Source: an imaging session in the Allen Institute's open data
# When a pattern ends, resting visual cortex falls briefly quiet

In this mouse, a striped pattern changed overall cortical activity more by leaving the screen than by arriving. Its arrival changed the total very little, because a fifth of the neurons were excited while twice as many were pushed down. But a fifth of a second after it vanished, neurons in two visual areas and at four depths went quiet together, including neurons that had ignored it. Then they came back, and many that the pattern had held down rebounded.

The experiment was built to look for signals of surprise. In an animal that sat still for most of an hour, this ordinary response to a pattern's end accounts for most of what looked like surprise. It also shows how much of a resting cortex's response is made by removing activity that was already there.

## The cells and the experiment

Primary visual cortex (V1) receives the eye's signals through the thalamus and exchanges them with its neighbour, the lateromedial area (LM). Two-photon imaging followed 2,029 cell bodies, 1,156 in V1 and 873 in LM, for 74 minutes in a female mouse aged four and a half months. Each area was sampled near 70, 200, 320 and 410 µm below the surface. These depths correspond roughly to the top of layer 2, layer 2/3, layer 4 and upper layer 5.

Excitatory and inhibitory neurons alike carried jGCaMP8s, a calcium indicator here tethered to ribosomes to keep it in the cell body. Activity is given as the percentage rise of fluorescence above baseline (ΔF/F), differences as percentage points, and ± as a standard error. Stimulus-specific signals began about 0.1 s after each stimulus, as expected if the timing is right.

This was the first session of the Allen Institute's OpenScope prediction protocol, and the mouse had no task. For 28 minutes it watched a loop of four drifting striped patterns, or gratings, at 90°, 45°, 0° and 45°, followed by a grey gap. Each item lasted 0.27 s. In 140 of 1,248 loops the third item was altered, 35 times in each of four ways. It was omitted, or replaced by the 45° grating, the 90° grating or what was apparently a screen without stripes. Separate gratings in 14 directions came before and after the loop. Later came a back-to-back stream in random order, one grating at irregular intervals, and further stimuli including a movie.

The mouse moved during only 8% of the first 52 minutes, and mostly sat with a small pupil and partly lowered eyelids. It then ran for 90% of the remaining time. Below, "quiet" means still with a small pupil, and "aroused" means moving or with a dilated pupil.

## A pause shared by two areas

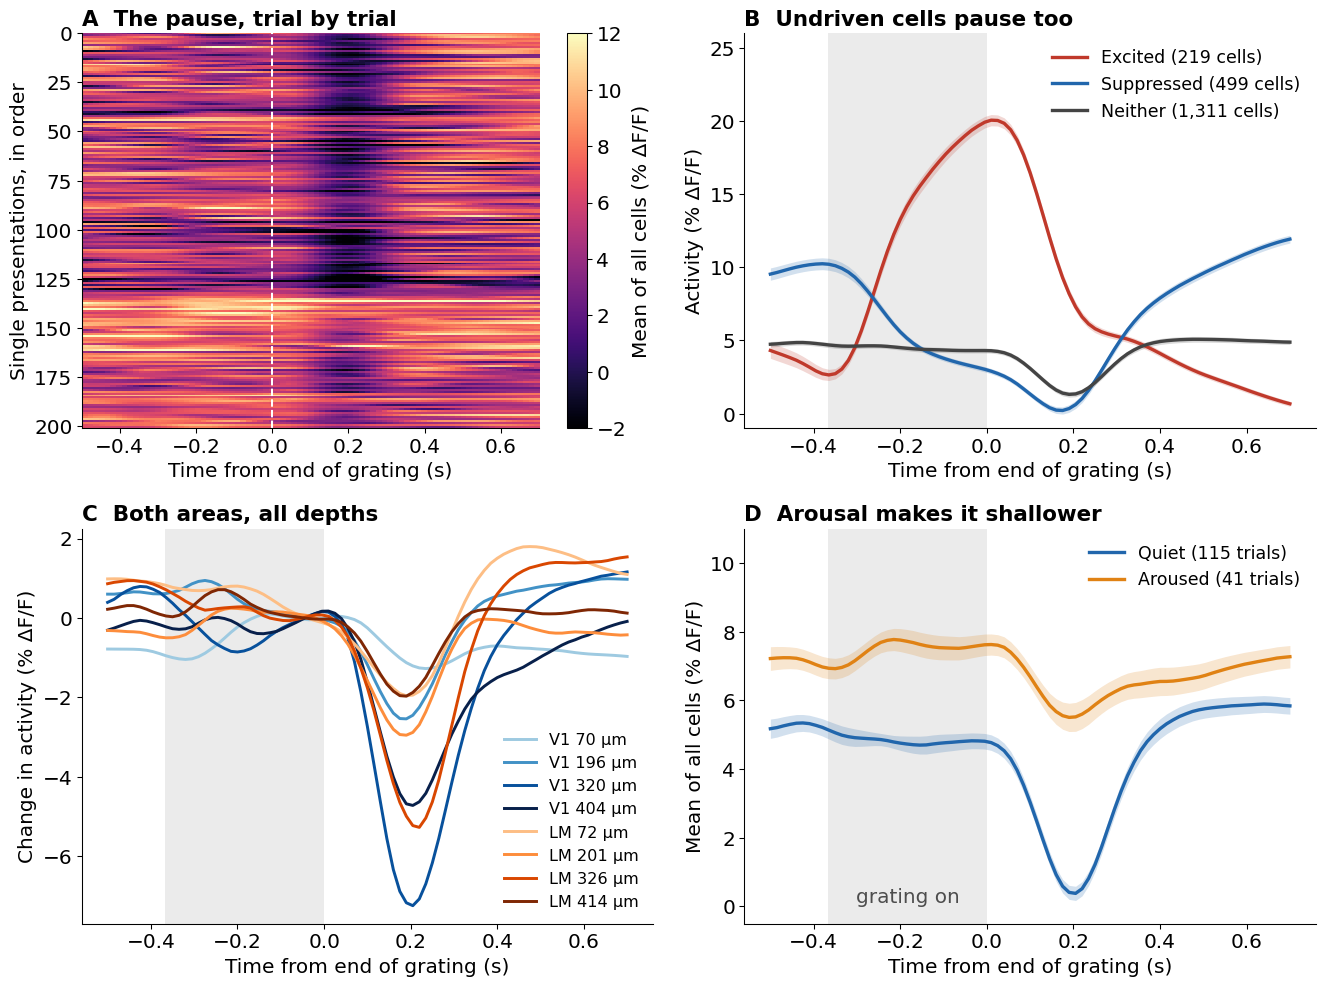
When a grating gave way to grey, mean activity fell from 5.7% to below 2%. It reached its floor at about 0.2 s and had largely recovered by 0.4 s. The trough was roughly 0.15 s wide, close to the limit of what the imaging can resolve. Firing, as inferred from the calcium signal, dropped to about a third.

The population dipped after 92% of 952 gratings, against 48% at random times. In 61% of cells, activity in the trough was reliably lower than both just before and just after it; about 200 trials were enough to show this in 32%. The share peaked at 83% in V1 at 320 µm, near where thalamic input arrives. It was lowest in the shallowest cells, at 17% in V1, where signals were weak, and 36% in LM. A deep pause in V1 came with a deep one in LM (correlation 0.78 across trials), though the two areas rose and fell together just as closely at other times.

The pause is more than the fading of a visual response. The 1,311 cells that a separate set of trials showed to be neither clearly excited nor suppressed by the grating held steady on average while it was on. When it ended they fell from 4.3% to 1.4%, then returned to 4.8% (panel B). A more sensitive test left about 740 indifferent cells, and these too fell, from 3.3% to 0.8%. Cells already suppressed by the grating fell further still. Nor was the pause learned during the session, since it was near full size over the first 20 gratings. It did not run on an internal clock either, because it disappeared when a scheduled grating was left out.

The wheel and eyelids did not move with the pause. Cell bodies dimmed about twice as much as the surrounding tissue, and 37% of cells still paused reliably when that background was subtracted in full.

The pause was weaker during arousal. After the irregularly timed gratings it was 4.1 points deep in the quiet mouse and 1.4 in the aroused mouse (panel D). In the loop the figures were 3.4 and 1.3, and after the 14-direction gratings 3.6 and 2.2. Within quiet periods, however, its depth did not follow pupil size.

Electrical recordings suggest a mechanism. In mouse V1, the end of a stimulus often starts a 3–6 Hz rhythm in which both excitatory and inhibitory cells are strongly hyperpolarised (Einstein and colleagues, 2017). The rhythm engages all layers and is opposed by movement (Senzai and colleagues, 2019). The pause could be its first silent phase. My guess is that thalamic drive drops abruptly and the recurrent excitation that sustains background firing collapses with it. The averages here show one trough and no train, however, and the thalamus was not recorded.

## A repeated grating also triggers the pause

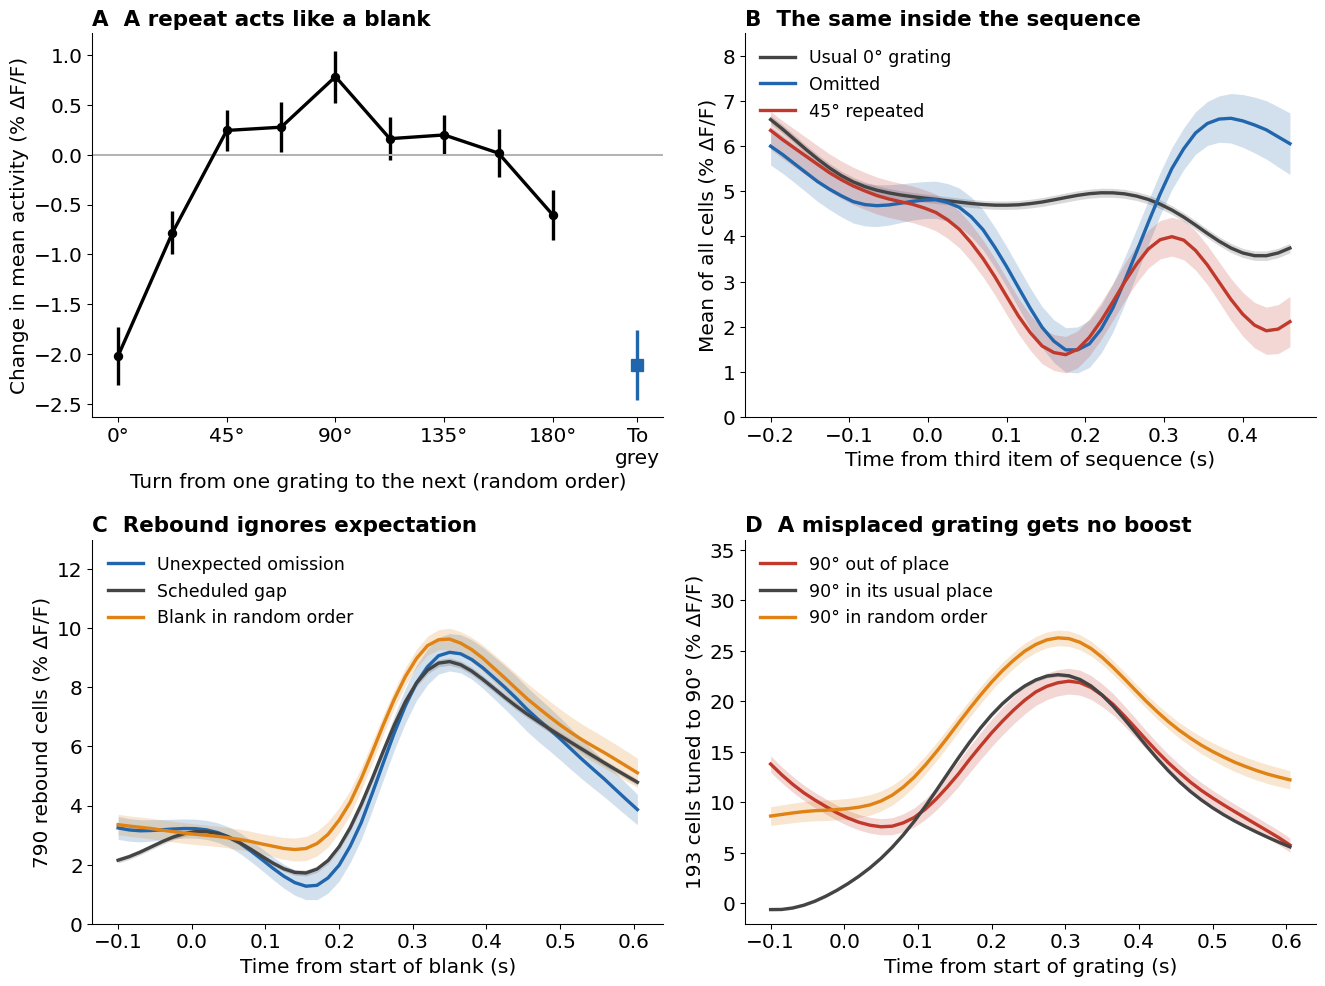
The screen did not have to go blank for the cortex to pause. In the random stream, a grating sometimes followed itself by chance. On those 67 occasions mean activity fell by 2.0 ± 0.3 points, as much as when the screen turned grey (2.1 points). A turn of 22.5° gave a fall of 0.8, and a reversal of direction a fall of 0.6. Turns of 45° to 157.5° gave no fall, and a right-angle turn raised activity by 0.8 (panel A). Even the 1,114 cells that no drifting grating clearly excited fell by 1.2 points at a repeat.

The loop showed the same thing. Repeating the 45° grating in the third position lowered activity by 3.0 points, as omitting the item did. The usual 0° grating left activity level (panel B).

Each grating apparently restarted from the same position after drifting about half a cycle. If so, a repeat made the bright and dark stripes swap places. One explanation is that any abrupt change withdraws the current input. A new orientation recruits a fresh set of neurons quickly enough to keep the network going, while a repeat calls on neurons that have just been driven and are briefly less responsive.

The angle of the turn cannot be the whole rule. Within the loop, the two turns into the 45° grating also lowered activity, by 1.9 and 1.1 points. That grating was the most frequent and its response the most weakened, so the strength of the incoming drive may be what counts.

## The apparent omission signal is a rebound

Between 0.3 and 0.5 s after the third grating was omitted, 596 cells (29%) were more active than in an ordinary loop. Taken alone, that looks like a widespread report that something expected had failed to appear.

But the cortex did the same after blanks that broke no rule. After ordinary separate gratings, 790 cells (39%) rose above their level during the grating as the pause ended. They made up about half the cells near 200 µm and about a third near 320 µm. These cells reached 8.0 ± 0.6% after the unexpected omission, 7.9 ± 0.1% after the fully predictable gap that closed each loop, and 8.6 ± 0.4% after blanks in the random stream. All three responses peaked near 0.35 s (panel C). Across the whole population, before the next grating took effect, only 22 cells responded more to the omission than to the scheduled gap, and 21 responded less.

The rebound needed the stripes to go away. After a repeated grating, which caused an equally deep pause, the rebound cells reached only 2.5%. On steady grey they averaged about 9%, and only one in six clearly overshot its own grey level when a grating ended. Most of the response is therefore probably release from the suppression that gratings impose.

The stripeless screen brought a smaller pause and a similar rebound. It also excited about 100 cells more than the gap did, but it had no matching control, and a change in brightness could explain that.

A misplaced grating gained nothing from being unexpected. The 193 cells tuned to 90° reached 17.8 ± 1.2% when it replaced the third item, 18.8 ± 0.2% in its usual place, and 22.3 ± 0.7% in the random stream (panel D). Fewer than ten of the 2,029 cells responded more to the misplaced grating than to both of these and to the item it replaced. Neither this response nor the omission response grew reliably from the first half of the loop to the second.

This does not rule out prediction. The misplaced grating came only half a second after its twin, so adaptation could have hidden a modest boost. Other work has found enhanced responses to unexpected orientations (Tang and colleagues, 2023). After four days of sequence training, V1 cells signalled a missing transition, though not a substituted item (Knudstrup and colleagues, 2024, a preprint). One session of exposure in a mostly resting mouse produced no clear sign of either.

## Gratings suppress twice as many cells as they excite

A pause is visible only if there is background activity to lose, and this cortex had plenty. After at least 0.85 s of grey, a full-screen 0° grating excited 22% of cells, by 12 points on average. It suppressed 42%, by 7 points. Mean activity went slightly down, from 6.4% to 5.8%. The suppression was present in the raw fluorescence, so background correction did not create it, and other directions gave a similar ratio.

State seemed to tip the balance. The 0° grating lowered mean activity by 1.2 ± 0.3 points in the quiet mouse and raised it by 1.5 ± 0.4 in the aroused one, though the aroused trials came mostly from two episodes. A likely mechanism for the suppression is that the driven minority recruits broadly tuned inhibition, which removes spontaneous firing from the rest. Large stimuli are known to engage such inhibition strongly.

Large calcium events were rare against this background. The median cell produced 3.7 a minute that stood five times above the noise, and the middle 80% of cells ranged from 0.5 to 12. A typical event reached 72% ΔF/F and lasted about 0.25 s at half height. Events clustered in time, with intervals 1.6 times as variable as those of a random process. The busiest tenth of cells produced 30% of them.

During any one grating only 3.7% of cells had a large event, no more than in an equal stretch of grey. Gratings changed which cells fired hard, not how many. Even its best direction drew such an event from the median grating-driven cell on just 15% of trials. These events are probably bursts, with single spikes going uncounted. Yet 81% of cells carried some tuning, and the population's full activity identified which of 14 directions had been shown on 96–99% of held-out trials. Unreliable cells added up to a nearly exact message, even with the eyelids lowered.

## Deep cells answer most strongly when the mouse stirs

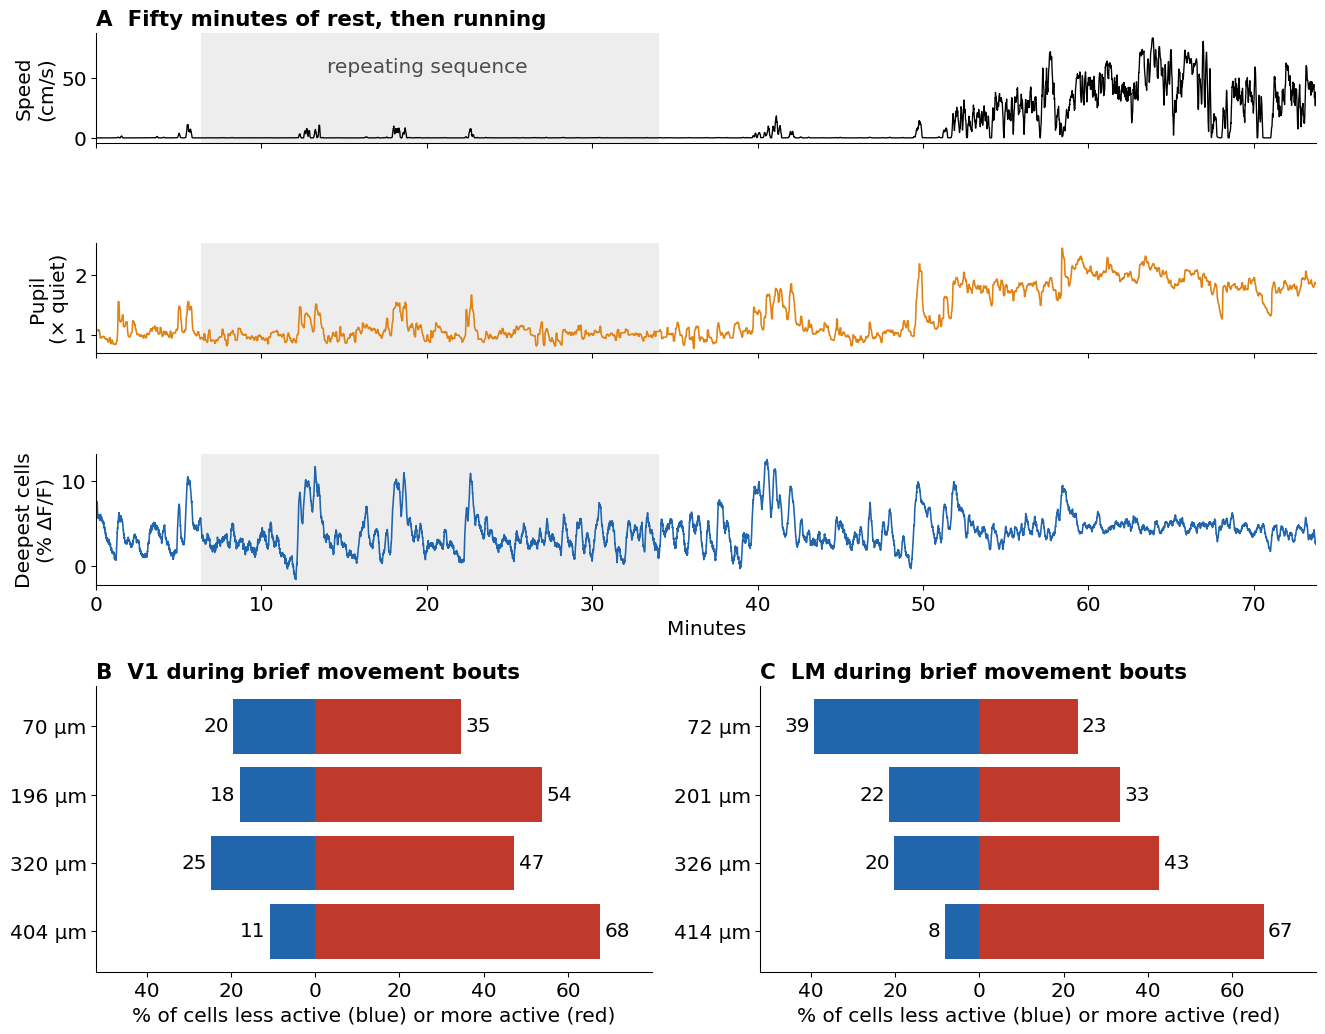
During the long rest the mouse occasionally stirred, moving at about 6 cm/s while its pupil widened. These bouts sorted the cortex by depth. Near 410 µm, 68% of V1 cells and 67% of LM cells became more active, and only 11% and 8% became less so. Inferred firing at that depth rose 2.2-fold in both areas, against 1.0- to 1.8-fold higher up. At the top of LM the balance reversed, with 23% of cells rising and 39% falling.

Cells kept their sign and strength from early bouts to late ones (correlation 0.78). The population also became less synchronous. During the loop, the mean correlation between pairs of cells, apart from their stimulus responses, halved with arousal, to about 0.02.

Sustained running separated the two areas. In the minutes before it began, deep LM cells averaged 2.6% at rest and 8.3% during slow bouts. A few minutes into the run, at 39 cm/s and with the pupil as wide as in the bouts, they were back at 2.9%. Deep V1 cells fell only part of the way, with values of 2.9%, 7.6% and 5.6%. Raw fluorescence followed the same course. Over five minutes of the run under one stimulus, deep V1 activity followed speed, from 1.6% in brief stops to 6.3% above 45 cm/s (correlation 0.53). Deep LM activity instead fell as the mouse ran faster (−0.41).

The deep LM cells may therefore mark the passage from rest to alertness, while those in V1 also reflect locomotion itself. Acetylcholine and noradrenaline rise in cortex with arousal and are plausible causes, though neither was measured. The stimulus also changed as the run began, so the decline from the bouts cannot be assigned to state alone.

## Activity fades within a minute, but responses grow over half an hour

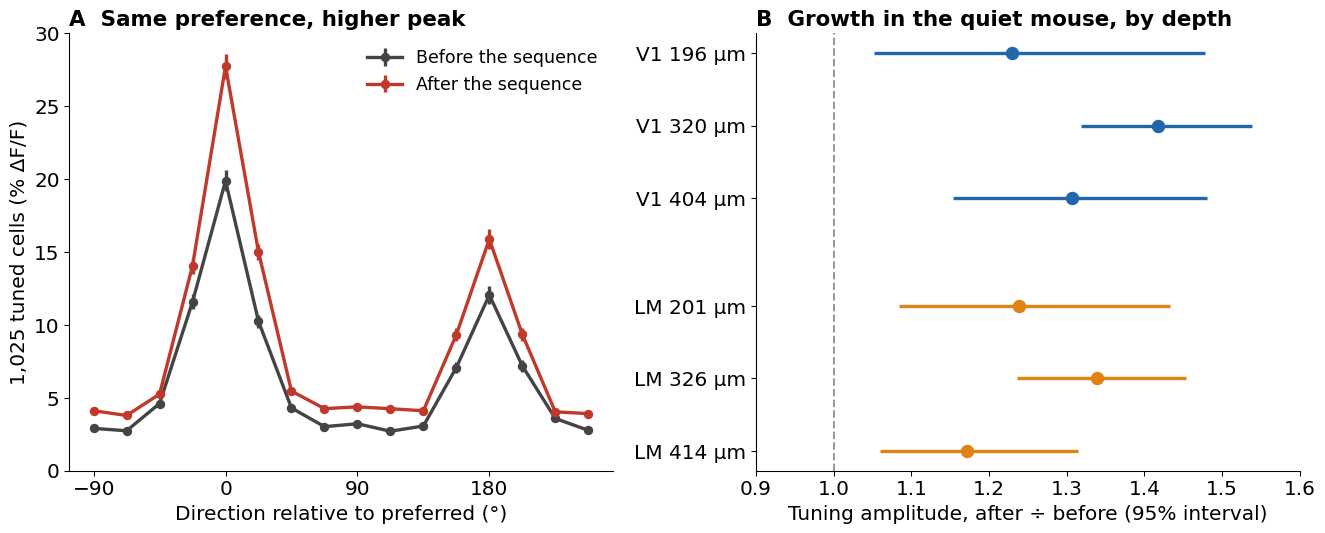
Inferred firing in the session's first 20 s was 1.5 times its level a few minutes later, at the same pupil size. The start of the movie brought a similar surge, which faded over about a minute. Adaptation is one explanation, but the first surge coincided with the start of imaging and the second with the widest pupil of the session.

The 45° grating, shown twice in every loop, drew only 11–12% from its cells, against 20% in the random stream. The gratings shown once per loop lost only about a fifth. This fits adaptation specific to the stimulus, although the random stream came later and found the mouse more aroused. Frequency was not the only factor. After an omitted item the 45° grating too lost only a fifth, so suppression by the preceding grating probably contributes.

The slow trend went the other way. More than a thousand loops did not wear the responses down. In quiet periods, cells tuned to the 0° item rose from 10% in the first fifth of the loop to 15% in the last, while those tuned to the other two items rose slightly.

When the 14 directions were shown again, in the same order as before, tuned cells answered their preferred direction with 28% instead of 20% (panel A). In quiet trials, the amplitude of tuning across the population had grown by 27% (95% interval 21–33%). Growth appeared at all six deeper sites and reached 42% in V1 at 320 µm (panel B). The two shallowest sites, each dominated by a single cell, gave no reliable estimate. The late part of the response grew by 37% and its onset by only 10%, so responses had become more sustained.

This was not a memory of the loop's directions. Peak responses grew 1.5-fold in cells preferring them, 1.6-fold in cells preferring the opposite directions, and 1.4-fold across all directions absent from the loop. Rising arousal is an unlikely cause, since pupil size was unchanged and the eyelids were lower. The focal plane moved only 4–6 µm over the session, and baseline fluorescence changed by about 7% or less.

A slow weakening of the inhibition that cuts responses short would fit. So would a deepening of rest that the pupil does not reveal. The eye's resting position also shifted, and with no session lacking the loop, exposure cannot be separated from the passage of time.

## Preferences hold while gain changes

What each cell preferred changed far less than how strongly it responded. Of 941 cells clearly tuned at the start, 84% preferred an orientation within 22.5° of the original half an hour later, where chance would give 39%. Most of the apparent change was noise. With equal numbers of trials, agreement was 88% within a block and about 83% across the interval, which leaves room for a small real drift.

A readout built only on the early responses still identified 96% of the later gratings. This fits the usual view that orientation preference rests on stable wiring, while inhibition and neuromodulation set the gain. In this one mouse, the pattern across cells said reliably what was on the screen. Their summed activity said more about whether something had just ended, and how alert the animal was when it did.

